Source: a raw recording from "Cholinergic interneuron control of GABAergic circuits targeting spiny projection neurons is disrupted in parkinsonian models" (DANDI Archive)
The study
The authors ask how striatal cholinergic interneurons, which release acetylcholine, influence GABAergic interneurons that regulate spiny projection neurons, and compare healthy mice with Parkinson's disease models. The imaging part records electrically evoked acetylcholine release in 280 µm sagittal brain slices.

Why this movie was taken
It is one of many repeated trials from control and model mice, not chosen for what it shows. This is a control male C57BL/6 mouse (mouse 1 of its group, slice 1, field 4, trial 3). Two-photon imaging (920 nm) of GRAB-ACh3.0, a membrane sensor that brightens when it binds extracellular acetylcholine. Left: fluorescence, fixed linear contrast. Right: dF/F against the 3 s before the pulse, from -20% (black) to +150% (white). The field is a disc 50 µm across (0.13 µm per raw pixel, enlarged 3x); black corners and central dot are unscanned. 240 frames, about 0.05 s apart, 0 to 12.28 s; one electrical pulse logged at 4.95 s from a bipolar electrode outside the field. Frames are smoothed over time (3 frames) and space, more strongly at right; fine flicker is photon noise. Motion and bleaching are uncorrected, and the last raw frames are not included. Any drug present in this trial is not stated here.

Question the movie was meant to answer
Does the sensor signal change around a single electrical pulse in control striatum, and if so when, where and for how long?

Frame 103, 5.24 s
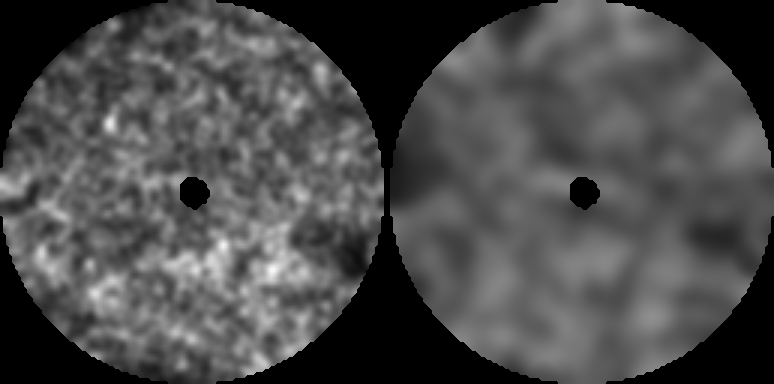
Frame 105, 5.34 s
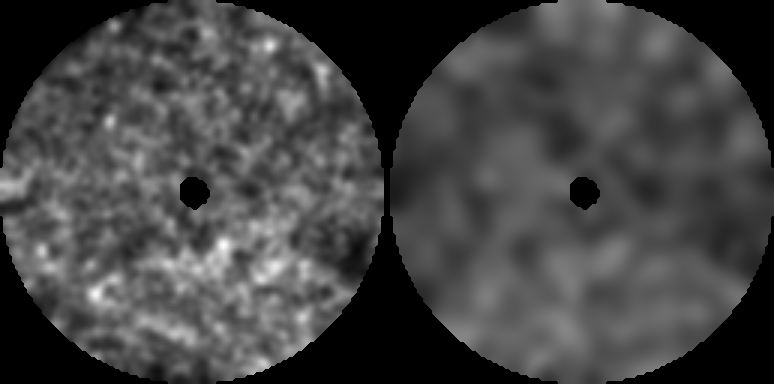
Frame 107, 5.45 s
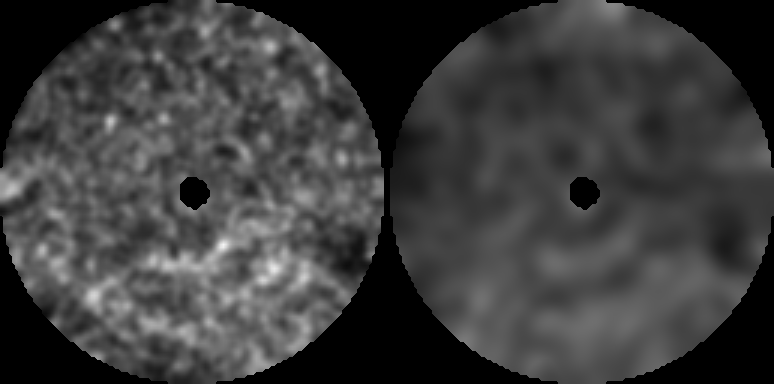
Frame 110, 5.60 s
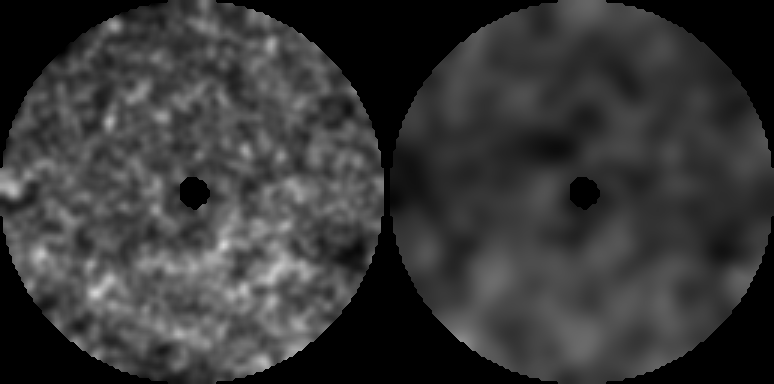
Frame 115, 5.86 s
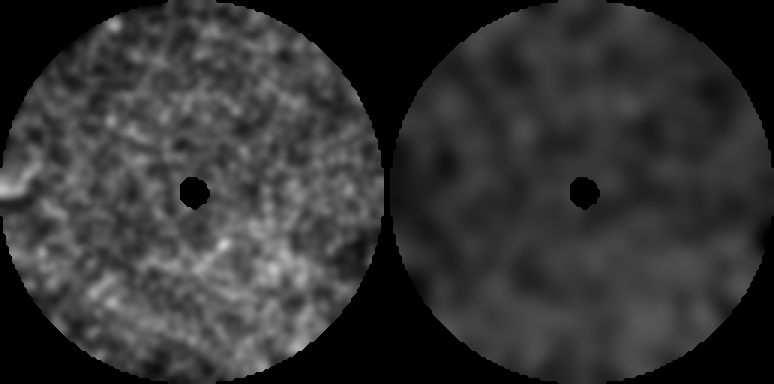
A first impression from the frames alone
Neuropil below the centre peaks like the rest but clears its acetylcholine signal more slowly. Frames: the field peaks fairly evenly (most neuropil about 65-85% dF/F at 5.04 s), then splits. By 5.45 s the zone below the centre averages about 33% against 19% in the upper half, and it stays higher until about 6.7 s. The notes record that three other control fields show no such zone. Established: in other striatal slices an acetylcholinesterase inhibitor lengthens this sensor's decay without raising the single-pulse peak (PMC13449880), and classical histology finds less acetylcholinesterase in striosomes than in the surrounding matrix. Inference: a similar peak with a longer tail is what a locally enzyme-poor patch, perhaps a striosome edge crossing the field, would produce. The zone is also brighter at rest, so dense sensor buffering or rebinding acetylcholine is a second possibility. Prolonged local release or a small tissue shift could also produce it.

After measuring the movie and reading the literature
One patch holds its acetylcholine signal longer
In one trial of one healthy mouse brain-slice field (1 of 6 fields examined showed it this strongly), the acetylcholine signal from one electrical pulse rose about equally everywhere but faded about 1.6 times more slowly in one patch, for a reason not yet tested.

What is missing comes first: no repeat trial of this field, no esterase inhibitor and no compartment stain was available, so the cause is untested. What follows is one trial of one field.

A single pulse makes cholinergic axons across this 50 µm disc of control striatum release acetylcholine. The sensor rises in step: tissue below and above the centre is at 31% at 4.93 s and near 80% at 5.04 s. They then part. The lower zone falls to half in 0.41 s and a quarter in 0.92 s, the upper in 0.26 and 0.41 s. At 5.4-5.5 s the lower quadrant reads 35% against 17-21% elsewhere.

The slow tissue is one coherent patch of 324-484 µm². Because it was noticed by eye, I searched every position: the best patch exceeds the rest by 12.5 points against at most 4.9 in other windows, and a patch chosen on early tail frames alone is still slower later. Drift, clipping, offset and resting brightness do not account for it. The movie's smoothing treats all tissue alike, so it could not slow one patch.

The strong patch occurs in 1 of 6 fields. Half-disc asymmetry is small in the other five, but the patch search finds weaker slow patches above noise in two of them, one of which does not hold up between early and late frames. So graded unevenness may be more common, while this strength is so far unique.

Why would acetylcholine linger? An esterase-inhibiting drug lengthens this sensor's response to one pulse without raising the peak, and the patch does likewise untreated. It decays as a single slow exponential while the top has an added fast phase, and its edge is about a diffusion length wide. I put slower removal at 40%. Prolonged release is nearly level at 38%: it fits the traces well, and a round patch peaks modestly higher than its surroundings, 72 against 64%. Against simple slowing, a stretched copy of the upper trace fits badly, and one model gives diffusion the main role in ending fast local signals. A striosome edge is a guess.

The source paper averages trials per region and, in what I read, reports no within-field decay map. The nearest result I opened is the drug study; what is new is the same form in an untreated patch beside faster tissue. Published striatal microdomains are behavioural and use tiles as large as this field.

Next step: map decay in trials 1 and 2. A tissue property should stay in place; a release event need not.

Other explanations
1. Prolonged or delayed extra release, about 38%. For: top trace plus an event beginning 0.14 s after the peak with tau 0.85 s (rms 2.1), or release smeared over 0.41 s (rms 2.1), fits; slightly higher peak in a round patch. Against: no second bump; the event's own decay would be slower than that of either region.
2. Dense sensor buffering or rebinding, about 7%. For: zone brighter at rest. Against: block correlation 0.03 and a difference at matched brightness.
3. Higher acetylcholine hidden by sensor saturation, about 5%. Against: no flat top; other fields reach 87-111%, though ceilings may differ between fields.
4. Inflow from outside the plane, or a depth or slice-health gradient, about 6%. In-plane inflow is disfavoured, since the tail eases toward the rim; out-of-plane is not excluded.
5. Tissue shift, scanning, averaging, display or offset, about 4%. The slight texture loss in the tail (0.91 v 0.95) is the one result leaning this way. Time smoothing over 3 frames (0.15 s) and spatial smoothing act equally across the field and cannot make one patch slower; spiral order separates centre from rim, not top from bottom; an offset error leaves the ratio unchanged. The excerpt is one trial, so a rare event in this trial is not excluded.

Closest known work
Nearest opened: PMC13449880 (passages). Same sensor, striatal slice, single pulse; esterase inhibition by RS67333 leaves the peak and lengthens the tail. Left as new here: the same form in one untreated patch beside faster tissue, in 1 trial.
- PMC12711930 (passages opened): striatal acetylcholine microdomains in behaving mice, about 50 x 50 µm tiles. Heterogeneity is the same idea; the tile is as large as this whole field, and it does not concern decay after a single pulse.
- PMC8878708 (passages opened): model of diffusion and hydrolysis, no such measurement.
- PMC8551084 (passages opened): fast and slow dopamine domains in rat patch and matrix; other transmitter, in vivo, patches faster.
- PMC10611775, acetylcholine waves (search result only), not opened.

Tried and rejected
- Motion: no shift through the tail. Offset error: ratio unchanged. Resting brightness: no block-level link.
- Choosing the patch after seeing it: patch search and early/late split still support it.
- 'No other field has any slow patch': rejected. 2 of 5 have weaker ones above noise, one of them inconsistent.
- Simple time-stretch of the top trace: poor fit.
- Literature searches for a within-field decay map or striosomal clearance: nothing matching.
- First reader's numbers (33 v 19% at 5.45 s, end near 6.7 s) are close to mine (36 v 19%).

